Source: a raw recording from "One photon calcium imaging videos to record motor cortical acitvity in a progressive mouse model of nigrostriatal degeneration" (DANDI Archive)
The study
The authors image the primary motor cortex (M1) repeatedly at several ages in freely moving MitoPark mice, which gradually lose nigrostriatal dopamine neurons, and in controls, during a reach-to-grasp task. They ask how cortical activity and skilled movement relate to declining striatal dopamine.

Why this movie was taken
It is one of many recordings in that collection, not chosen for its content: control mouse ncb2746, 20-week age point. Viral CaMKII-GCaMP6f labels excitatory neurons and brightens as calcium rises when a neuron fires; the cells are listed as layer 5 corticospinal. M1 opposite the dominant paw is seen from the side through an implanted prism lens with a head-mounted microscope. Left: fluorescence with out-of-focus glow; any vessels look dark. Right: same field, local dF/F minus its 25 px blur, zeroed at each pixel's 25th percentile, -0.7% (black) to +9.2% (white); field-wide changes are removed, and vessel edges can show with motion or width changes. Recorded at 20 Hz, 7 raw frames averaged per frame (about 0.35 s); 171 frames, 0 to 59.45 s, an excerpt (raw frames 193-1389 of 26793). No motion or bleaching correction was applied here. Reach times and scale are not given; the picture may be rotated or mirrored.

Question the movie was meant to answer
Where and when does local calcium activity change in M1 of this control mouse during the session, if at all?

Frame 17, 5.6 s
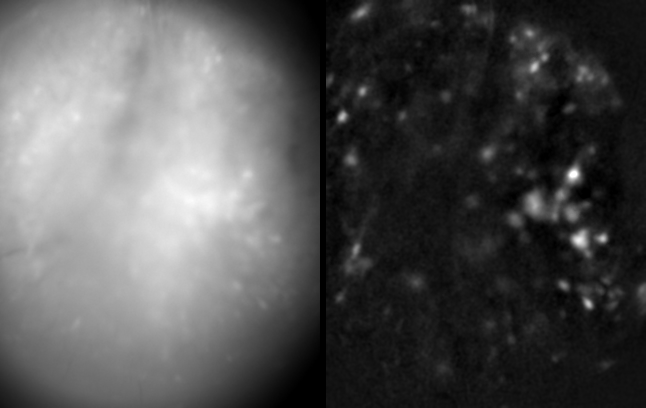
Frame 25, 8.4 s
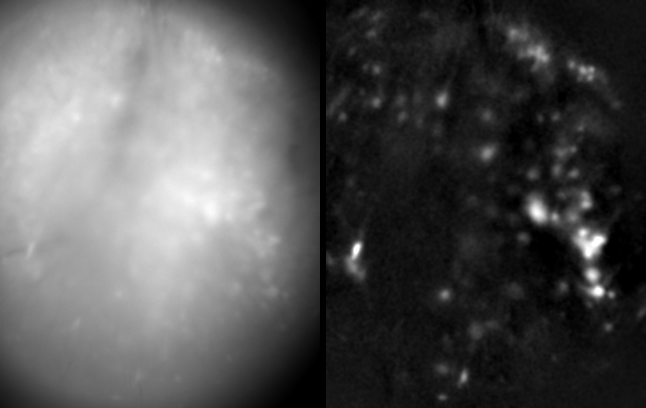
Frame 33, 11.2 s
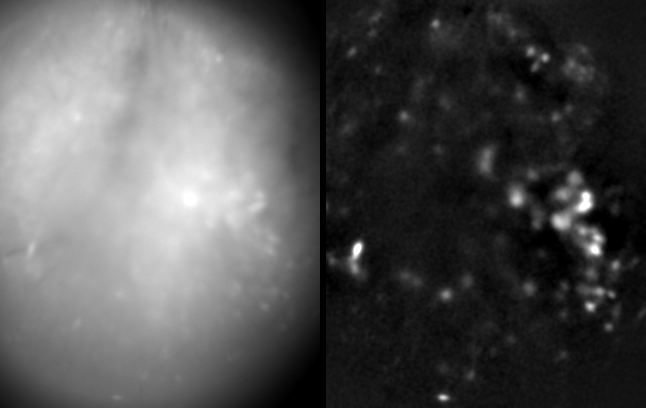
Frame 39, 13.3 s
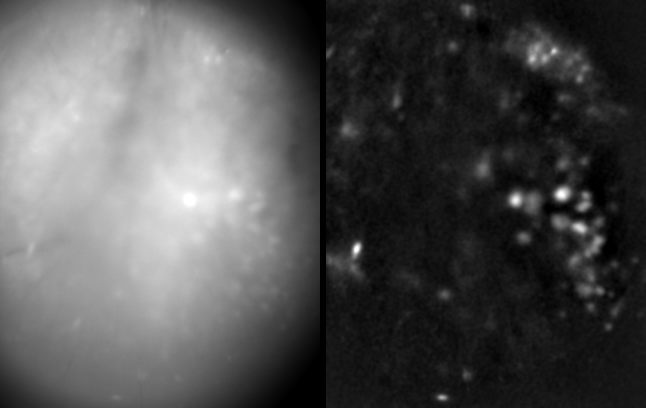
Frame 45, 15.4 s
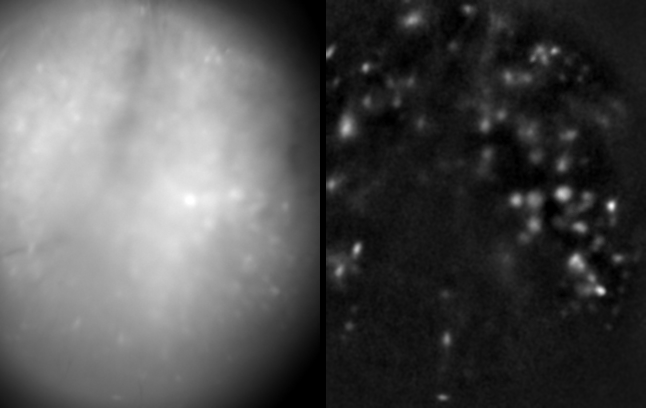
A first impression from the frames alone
Neuron with two smooth, many-second calcium events separated by about thirty quiet seconds. Seen: it builds for about six seconds and falls about as slowly, cresting near 10.8 and 54.2 s, in dF/F and raw fluorescence. It passes smoothly through the population's brief surge at 52-53 s. Established: GCaMP6f decays much faster than this after a brief burst. Inference: slow ramping firing tied to posture, arousal or task phase. Slow calcium handling in a perivascular, unhealthy or non-neuronal labelled cell would look similar. A comparable event noted at 18 weeks argues against chance.

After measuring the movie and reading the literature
One cell with slow calcium at both ages
One cell in a mouse's motor cortex brightened over about six seconds and faded over about eleven, twice in a minute, and a source at the matching place did much the same once in a clip from two weeks earlier; why it is slow could not be determined.

What the claim most needs could not be run: there is no behaviour, no 20 Hz trace and no histology, so the cause of the slowness is untested.

What is seen: one compact, elongated source on a fine vessel brightens by 22-23%, cresting at 10.85 and 54.25 s. Rise takes about 6 s and width at half height is about 8 s; the first fall takes 11 s, so it is symmetric only above half height. Motion is at most 0.3 px, vessel contrast does not follow it, and both events share a footprint (r 0.99). Averaging seven raw frames cannot make events of this length, though it can hide sub-second steps. The saturated activity panel was not used for shape.

A source that registers to the same place two weeks earlier shows one slow event, rise 5.3 s, width 7.6 s. Its fall was longer (15.0 s), so the decay was not identical. In quiet stretches at both ages, 129 frames hold no fast event; injected 2% events were nearly always found there, but not during the rises.

Beyond this cell, relative event speed persists in 45 matched sources (smoothness rho 0.76, width 0.65), holds for high-signal and unclipped pairs, and vanishes when partners are swapped among near neighbours. A stable slow class is not shown: only 2 of 4 slow sources at 20 weeks and 2 of 7 at 18 weeks are strictly slow in the other session, and four of the seven show only brief or faint signals there. My earlier wording, that the cell and its slow neighbours always behave this way, was too strong.

Explanations. Slow reporting or clearance in a labelled neuron, about 45%: nucleus-filled virally labelled neurons are known to be slow (PMC9699699), and expression here was probably 10-12 weeks (inference). Real slow firing, about 28%: the trace alone cannot exclude it. Astrocyte, about 22%: M1 astrocyte timings match closely, and the early neurite-like line would also fit an astrocyte process, since somata follow processes there. That line is the best of 27 directions and fails to repeat at 18 weeks.

The source paper's passages that I read do not report slow cells or event-width stability. The nearest known result already covers slow virally labelled neurons; what is left is persistence of relative speed in one mouse. The observation is real but of modest interest until the cell type is known. Next: the full 20 Hz recordings with behaviour at all ages, and histology for nuclear filling and astrocyte markers.

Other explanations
1. Genuinely slow ramping firing with normal GCaMP6f decay: about 28%. For: with a short decay the inferred rate is the trace itself (r 0.99); quiet gaps contain no fast event, as expected if the cell is silent between ramps. Against: same slow form at 18 weeks, though a stable firing style would do that. Needs behaviour and 20 Hz data; not runnable.
2. Astrocyte or other non-neuronal cell: about 22%. For: M1 astrocyte soma events last about 12 s, rise about 5.7 s, decay about 7.6 s; source lies on a vessel; lack of fast events fits. Astrocyte somata also follow their processes, so the early line does not favour a neuron. Against: CaMKII promoter, compact elongated body, ordinary size (slow 36-66 px, others' median 70). Needs marker histology; not runnable.
3. Vessel, motion, focus or display artefact: under 3%; defocus was not measured separately.
4. Blur of several fast cells: about 2%; constant footprint (r 0.99) argues against.

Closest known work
NEAREST: PMC9699699 (opened, passages): nucleus-filled cortical neurons with AAV GCaMP6m in vivo show wide FWHM and slow on/off rates. Same: viral GCaMP, long expression, broad slow events. Differs: GCaMP6m/Syn, S1, nuclear images; the passages read do not follow one cell's kinetics across sessions. Left as new: relative event speed persisting over two weeks in 45 matched sources, one mouse.
PMC12767412 (opened, passages): M1 astrocyte event times close to these; identified astrocytes.
PMC10278990 (opened, passages): astrocyte soma follows processes, responses lag by seconds; S1, identified astrocytes.
PMC11265795 (opened, passages): slow aberrant AAV-GCaMP microwaves in hippocampus, not seen in neocortex; travelling groups.
PMC12192352 (opened, passages): macaque M1/SMA GCaMP6f miniscope; passages found do not mention slow cells.
PMC8060029 (opened, passages): spike-to-GCaMP6f calibration, nucleus-excluded cells; context.
PMC13252005 (opened, passages): source paper.

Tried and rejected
Motion, vessel contrast, brightness, population mean: no relation. Saturated panel: avoided. Matching at six shifted offsets: 4-12 chance pairs with smoothness rho -0.1 to 0.8, uninformative at that size; replaced by local partner swaps. All ROI thresholds were post hoc. Slow class stable over two weeks: not supported. Slow sources lower in the field: p 0.008 and 0.03 on only 4 and 7 sources, not claimed. Neurite at 18 weeks: not corroborated. Fast-event test by median residual: insensitive; redone with injections, valid in quiet stretches only. Slow decay against slow firing by deconvolution: not separable. Last literature search refused at the limit.

